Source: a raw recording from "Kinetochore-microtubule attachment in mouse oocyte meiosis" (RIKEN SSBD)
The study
The authors ask how the stability of kinetochore-microtubule attachments is regulated over time and space during meiosis I in mouse oocytes, including the part played by Aurora B and C kinases.

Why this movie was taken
It is one recording of a set made to follow Aurora B/C activity at chromosomes with an H2B-tagged FRET sensor. The archive says 500 nM AZD1152, an Aurora kinase inhibitor, was added 1.5 h after nuclear envelope breakdown. The frame of addition is not recorded, and the set may include untreated controls, so treatment of this oocyte is uncertain. Left: confocal fluorescence, maximum projection of 5 planes 5 µm apart; green is the donor (shorter-wavelength) channel, magenta the acceptor (longer-wavelength). They are scaled separately, so hue is not a calibrated ratio. Right: transmitted light, middle plane. Field 30 µm, 0.119 µm per pixel; 47 frames about 5.03 min apart, 0 to 231.3 min. The stage at the first frame is not recorded. Images are smoothed, with fixed contrast and no bleaching correction. Whole-field jumps are probably microscope re-centring.

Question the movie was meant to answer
How does the chromosome-targeted sensor signal behave over time in meiosis, and does it respond to Aurora inhibition?

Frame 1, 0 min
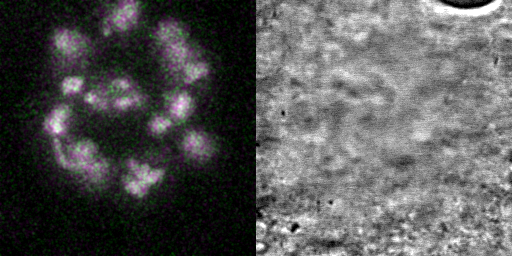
This is a mouse oocyte in meiosis I, where 20 bivalents (paired homologous chromosomes held together by crossovers) must attach to a spindle built without centrioles. Kinetochores must release wrong attachments before homologues separate. Aurora B and C, in the chromosomal passenger complex, phosphorylate kinetochore proteins and weaken their grip on microtubules, while opposing phosphatases stabilise it. The H2B-anchored sensor samples this kinase-phosphatase balance on chromatin. In the widely used Aurora B design, phosphorylation lowers FRET (PMC4798973), so inhibition should raise acceptor signal relative to donor. AZD1152 would test that, if this oocyte receives it.

The chromosomes are now condensed but not aligned. The sensor marks separate compact clumps spread around a ring or shell about 20 by 24 µm, with a few nearer the middle; the projection cannot tell which, and blurred clumps probably lie between the sampled planes. Transmitted light shows no clear nuclear rim or nucleolus, only a smoother area against more granular cytoplasm. Together these suggest prometaphase I before a bipolar spindle has gathered the bivalents. Control mouse oocytes individualise their chromosomes within an hour of nuclear envelope breakdown and start congressing at about 2 h (PMC4501430), so this oocyte may be roughly 1-2 h past breakdown, though that is inferred. Donor and acceptor coincide on every clump, confirming chromatin targeting; speckled differences between them look like noise, so this frame alone gives only a starting point for kinase activity.

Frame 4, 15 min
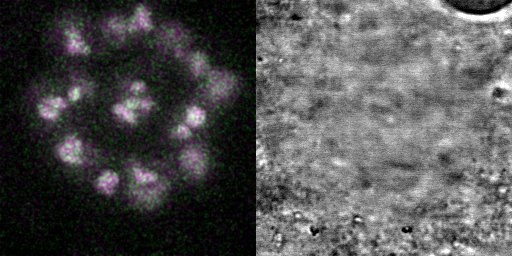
The bivalents are still in prometaphase and have not begun to congress, but they are moving relative to one another, so this is more than whole-field drift. Over 15 minutes the peripheral ones spread modestly, widening the ring from about 20 to 23 µm. The crowded clump at one side resolves step by step into two separate bodies, while the inner group draws from a loose row into a compact cluster.

In other mouse oocyte studies, acentriolar MTOCs form a microtubule ball after nuclear envelope breakdown, and chromosomes move out over its surface before a bipolar spindle forms. The spreading here fits that, with the inner cluster probably lying above or below the ball. Microtubules are not labelled, however, and slow rotation or depth changes could contribute; several clumps sharpen or blur as if moving between sampled planes.

Donor and acceptor still overlap without a consistent shift, so the sensor gives no visible sign of changed Aurora B/C activity or of inhibition.

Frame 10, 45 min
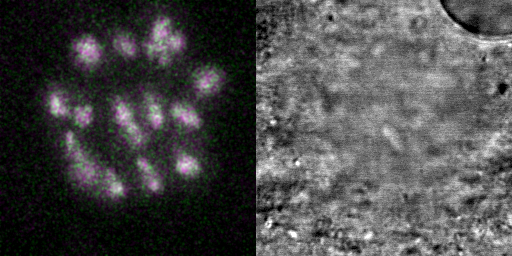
The bivalents are shifting from a scattered shell toward a shared orientation, probably because microtubule forces are gaining a bipolar axis. The ring first goes on spreading, to about 25 µm across at 20-25 min, then contracts to about 21 µm by 45 min. From 15 to 30 min the tight inner cluster loosens into separate bodies, and by 35 min several of these are rods about 3-5 µm long lying nearly parallel. They do not hold that direction: by 45 min the central rods have turned together by roughly 25°, while the group as a whole barely rotates. The bivalents are therefore pivoting nearly in place, as they would if the axis of pull were still settling. At 45 min a rod in transmitted light at the same place matches one of them.

In other mouse oocyte work, spindle elongation stretches homologous pairs toward opposite poles (PMC12457643). The parallel rods fit early stretching, but bivalents turning side-on would look similar. Many others remain round or differently oriented, and no equatorial plate has formed, so this is still prometaphase, with biorientation unproven.

Donor and acceptor still coincide without a sustained shift beyond the noise, so the reorientation brings no readable change in Aurora B/C activity.

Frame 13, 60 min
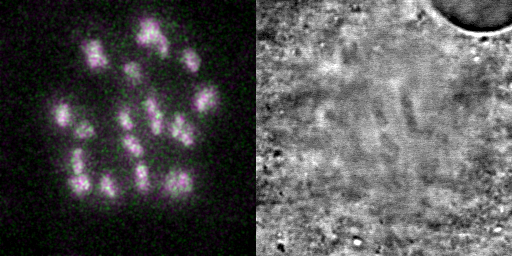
The bivalents are still in prometaphase, keeping a loosely shared orientation while they sort into separate bodies. The group stays about 20 µm wide and 22-23 µm along the rods' direction, with no equatorial plate, so congression has barely begun. One small upper bivalent drifts steadily inward, roughly 2-3 µm relative to its neighbours, while the upper cluster and the smear on the opposite side resolve into discrete bodies. At 60 min a central rod has a matching dark rod in transmitted light, supporting a real elongated bivalent.

Another central rod shortens through 55 min, then appears at 60 min as two end-to-end bodies with a narrow gap. These could be homologues stretched apart but still joined by a thin link, or two overlapping bivalents separating; the jump between frames favours caution, and one frame cannot show premature homologue separation. Its counterpart at 45 min may therefore have been two bivalents.

Donor and acceptor look matched across stretched and round bodies. Averaged over all chromatin, the acceptor-to-donor ratio now sits about 2% above its level of the first half hour. That is the direction expected if Aurora B/C phosphorylation falls, but a shift this small in uncalibrated channels could equally come from imaging, so it is not a readable kinase response.

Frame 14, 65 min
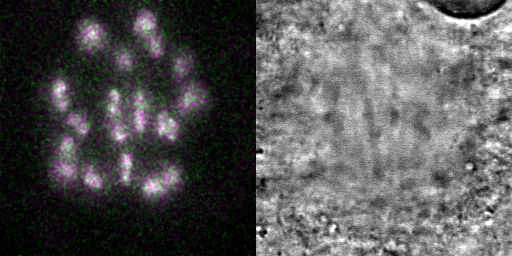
The central bivalents are coming further into line with one another, as expected if microtubules are pulling more of them along one emerging spindle axis. Between frames the rod that was tilted swings nearly parallel to its neighbours, while the one below it becomes thinner and sharper. A bivalent at the edge also lengthens into a two-lobed body. Homologues drawn toward opposite poles would look like this, but so would bivalents rotating side-on, so stable biorientation is still unproven.

The end-to-end pair persists, with about 3 µm between centres. Its upper member is now an elongated, two-lobed body in its own right, which favours two neighbouring bivalents over one stretched pair of homologues.

The chromosomes still occupy a broad region with no equatorial plate, so the oocyte remains in prometaphase. The dense group at one lower edge resolves into two bodies, perhaps through rotation or a depth change. Donor and acceptor remain matched, giving no readable change in Aurora B/C activity.

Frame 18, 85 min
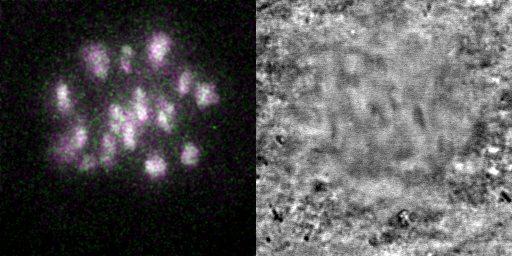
Early congression is probably under way, as bivalents from both ends of the group draw toward its middle. Along the rods' shared axis, the group shortens from about 22 to 17 µm, with the largest drop in the last five minutes, while its width stays near 20 µm. That directional flattening fits microtubule forces and chromosome-arm motors gathering bivalents toward an equator, though a tilting spindle would also foreshorten the group.

The lower central rod closes on its neighbours, first forming an end-to-end chain and then joining a compact central cluster. The former end-to-end bodies appear to move alongside each other, strengthening the case for separate bivalents. The paired bodies at the lower edge also part, from about 2 to 4 µm between centres, so bivalents still move individually.

Several rods remain roughly parallel, one matched in transmitted light, but there is no plate and biorientation is unproven. Donor and acceptor stay matched, so congression begins without a readable Aurora B/C change.

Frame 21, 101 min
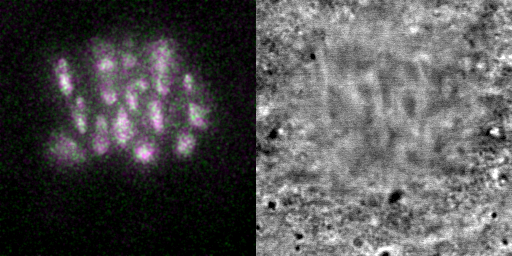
The bivalents are increasingly lying along one common axis, which suggests that the spindle has become more clearly bipolar and is pulling homologues toward opposite poles. The rod at one flank lengthens from about 3.5 to 4.5 µm and becomes two-lobed. Its inner neighbour emerges from a blurred clump as a thin, two-lobed rod of similar length, and others stay nearly parallel across the group. Faint streaks on the same axis appear in transmitted light by 101 min; these may be spindle fibre bundles, or the edges of chromosomes.

The compact central cluster loosens from 91 min into separate bodies, so it was temporary crowding rather than the start of a plate. The group still shortens along the axis, from about 17 to 15 µm, as slow congression would produce, but the bivalents remain in several tiers: prometaphase continues. Long smears near the upper edge could be stretched or overlapping bivalents.

Donor and acceptor show no group-wide shift. Individual bodies differ by up to about 20% either way in each frame, and which ones look acceptor-rich changes from frame to frame, so the acceptor-rich body near the lower edge at 101 min is within the noise.

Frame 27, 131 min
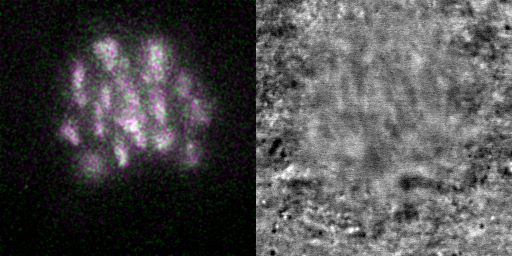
Congression has stalled: the bivalents keep their common axis but are not gathering into a plate, so prometaphase continues. By 106 min the blurred clump at one lower edge resolves into two bodies. Their separation grows from about 3 to 6 µm by 116-121 min as the lower one moves poleward, then falls to about 4.5 µm by 131 min as it blurs. That excursion and partial return suggests an attachment not yet balanced between poles, though movement in depth could contribute. The group lengthens to about 18-19 µm, then about 17 µm, so the earlier shortening to 15 µm was not lasting congression.

Other bivalents repack into a persistent but loose central cluster, while rods around it stay roughly parallel. Streaks on the same axis across the smooth region in transmitted light are probably spindle fibres, supporting a bipolar spindle.

Donor and acceptor show no lasting group-wide shift over this interval: the chromatin-averaged ratio only scatters by one or two percent from frame to frame, so Aurora inhibition is not evident.

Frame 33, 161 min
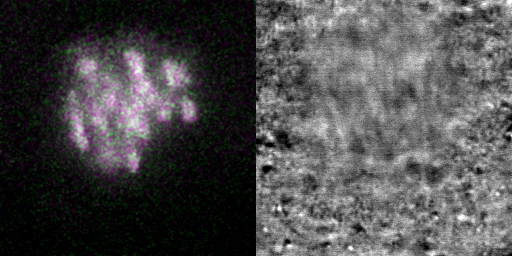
Congression has partly resumed, although the oocyte is still in prometaphase. The group shortens along the shared bivalent axis from about 17 to 14-15 µm, mostly by 146 min, and then holds. Its width also narrows, from about 18 to 16 µm, so the bivalents are packing together overall rather than simply flattening into a plate. A tilting spindle could add to the axial shortening.

The clearest mover is the low bivalent on one flank, which shifts toward the middle tier and sharpens by 151 min. The two bodies above it close into one clump, while its inner neighbour blends toward the centre. On the opposite flank, the rod and the body below it close their gap by 151 min and form a line about 7 µm long. This is more likely two bivalents end to end than one overstretched pair of homologues.

Streaks in transmitted light remain roughly parallel to the rods, consistent with a maintained bipolar spindle. Central bodies overlap too much to judge biorientation, and donor and acceptor show no sustained shift.

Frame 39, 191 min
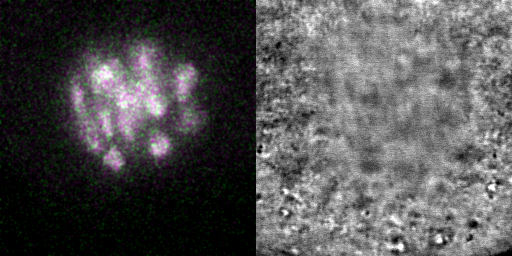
The bivalents keep tension along their shared axis but still fail to hold an equatorial plate, so this oocyte remains in prometaphase. By 166 min many resolve into parallel rods, and the group flattens along their axis from about 15 to 13 µm by 171-181 min while staying about 16 µm wide. By 191 min it is back near 15 µm: the compaction is reversed, though a tilting spindle could contribute.

A rounded bivalent at the lower edge shows the imbalance best. It stands apart from the central cluster at 171 min, rejoins it by 181 min, then separates again by 191 min, now about 1.5 µm further poleward relative to its neighbour than at 171 min. That back-and-forth is expected if its attachments are still unequal, though movement in depth could add to it. The neighbouring lower bivalent lies at the poleward edge of the group through most of the interval. The 7 µm flank line opens a clear gap by 171 min, supporting two bivalents rather than one overstretched pair.

Several bodies look rounder at 191 min, perhaps from rotation. The oocyte edge appears intermittently as focus shifts, so it does not establish spindle migration. Donor and acceptor show no sustained shift.

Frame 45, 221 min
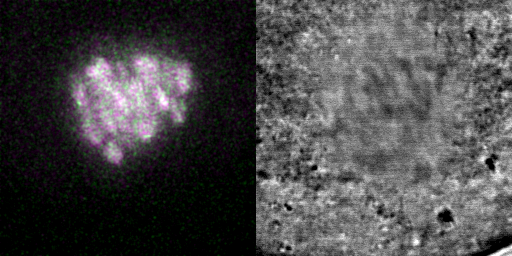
Congression has resumed, recovering the compaction lost at 191 min. The bivalents are gathered into a thick, loose equatorial band, suggesting late prometaphase approaching metaphase. The group reaches about 16 µm from end to end at 196 min, because of a long upper smear, then shortens to 13-14 µm from 201 min. This is about as compact as at 181 min, so the oocyte has regained its earlier alignment rather than passed it. Its width narrows only slightly, from about 15 to 14.5 µm. Apart from one outlier, the bivalents fit within about 10 µm along the axis. Spindle tilt could still contribute.

Both ends move in. The rounded bivalent displaced at 191 min returns to the cluster by 196-201 min, so its poleward excursion was again reversible, as if its pull was rebalanced. The upper smear contracts to a compact body, then joins the group by 211 min. The flank pair lines up over 7 µm, then draws together. The other lower bivalent still projects poleward, with a clear gap at 216 min, so alignment is incomplete.

Dark, roughly parallel streaks in transmitted light at 221 min fit aligned chromosomes or spindle fibres. Homologues have not visibly separated, and donor and acceptor show no sustained shift.

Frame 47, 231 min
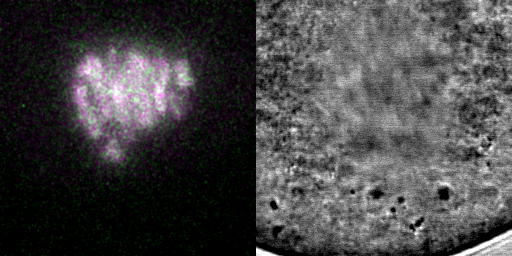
The bivalents hold the thick equatorial band without tightening it, so the movie ends in late prometaphase. At 226 min many resolve as parallel rods on the shared axis, and the group lengthens to about 14-15 µm before returning to about 13 µm at 231 min. This brief stretch could be spindle pull or a tilt, and is not anaphase, because no two separating chromosome sets appear.

The lower outlier parts from the band again at 226 min, then blurs at 231 min while still poleward, so its attachments are probably still unbalanced. On one flank a bivalent also separates sideways from its neighbours. The oocyte edge lies nearer at 231 min, but focus and re-centring prevent reading this as spindle migration.

Untreated mouse oocytes often take 7-10 h from envelope breakdown to anaphase I, so its absence here is no sign of arrest. The acceptor-to-donor ratio on chromatin ends only about 2% above its level in the first half hour, with no step in the last frames. Any Aurora response would need calibrated, bleach-corrected ratios and a known treatment time.

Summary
In mouse oocyte meiosis I, microtubules assembled without centrioles capture 20 bivalents. Tension favours keeping attachments to opposite poles, while Aurora B/C phosphorylation helps release wrong ones. In this movie, condensed bivalents began spread around a ring or shell about 20 by 24 µm (0 min), which widened to about 25 µm across by 20-25 min, perhaps around an early microtubule ball, and then contracted. From 35 min several became roughly parallel rods, whose shared direction then swung by about 50° until 65 min while the group itself barely rotated. By 101 min more shared one axis, with streaks in transmitted light probably marking spindle fibres. Microtubules were not labelled, so a bipolar spindle is inferred.

Congression came in steps. The group shortened along that axis from 22 to 15 µm between 65 and 101 min, re-lengthened, then compacted to 14-15 µm by 146-161 min and 13 µm by 181 min. It loosened at 191-196 min and was back at 13-14 µm from 201 min, no tighter than before. A tilting spindle could explain part of the shortening. The bivalents ended in a thick, loose equatorial band with one poleward outlier, consistent with late prometaphase. Homologues never visibly separated.

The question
The movie answers only the first half, and only partly. The H2B sensor stayed on the bivalents throughout, and total signal in both channels stayed within about 10% of its start, so bleaching was slight. The acceptor-to-donor ratio on chromatin rose by about 2% between the first half hour and 40-75 min, then stayed 2-3% above its start, with no later step. That is the direction expected if Aurora B/C phosphorylation falls. However, the channels are uncalibrated, and three sibling oocytes drift upward by 0.4-4% over the same time, one of them on to about 8% before returning. A lasting rise of 5% would have been detectable here; smaller or purely local kinase changes would not. Acceptor-rich single bodies, as at 101 min, occur in neighbouring frames too and are noise.

The movie does not answer whether the sensor responds to Aurora inhibition, because treatment and its timing are unknown. The small shift shows neither an inhibited nor an untreated oocyte, nor an unresponsive sensor.

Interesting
1. Bivalents shared an axis long before they aligned: parallel rods appeared from 35 min and were widespread by 101 min, but the group reached its final compactness only near 181 min, and held it from 201 min. Poleward pull may precede balanced attachment. Confidence in the order is moderate, and low for the cause. Labelled kinetochores and cold-stable microtubules would test it.

2. Lower bivalents moved poleward and then partly or fully returned (106-131 min; 171-181 and 191-201 min). This could reflect attachment correction or simply unequal forces on stable attachments. Confidence is moderate for the movement, and low for correction. Three-dimensional kinetochore tracking with timed AZD1152 and controls would separate these, ideally with sensor ratios measured for each bivalent.

3. The group narrowed across its axis, from about 19-20 µm at 85 min to 14-15 µm by 221 min, so bivalents did more than flatten into a plate. The spindle may have narrowed and drawn them together. Confidence is moderate for the narrowing, and low for the mechanism, since rotation could contribute. Three-dimensional imaging of tubulin and spindle poles would test it.

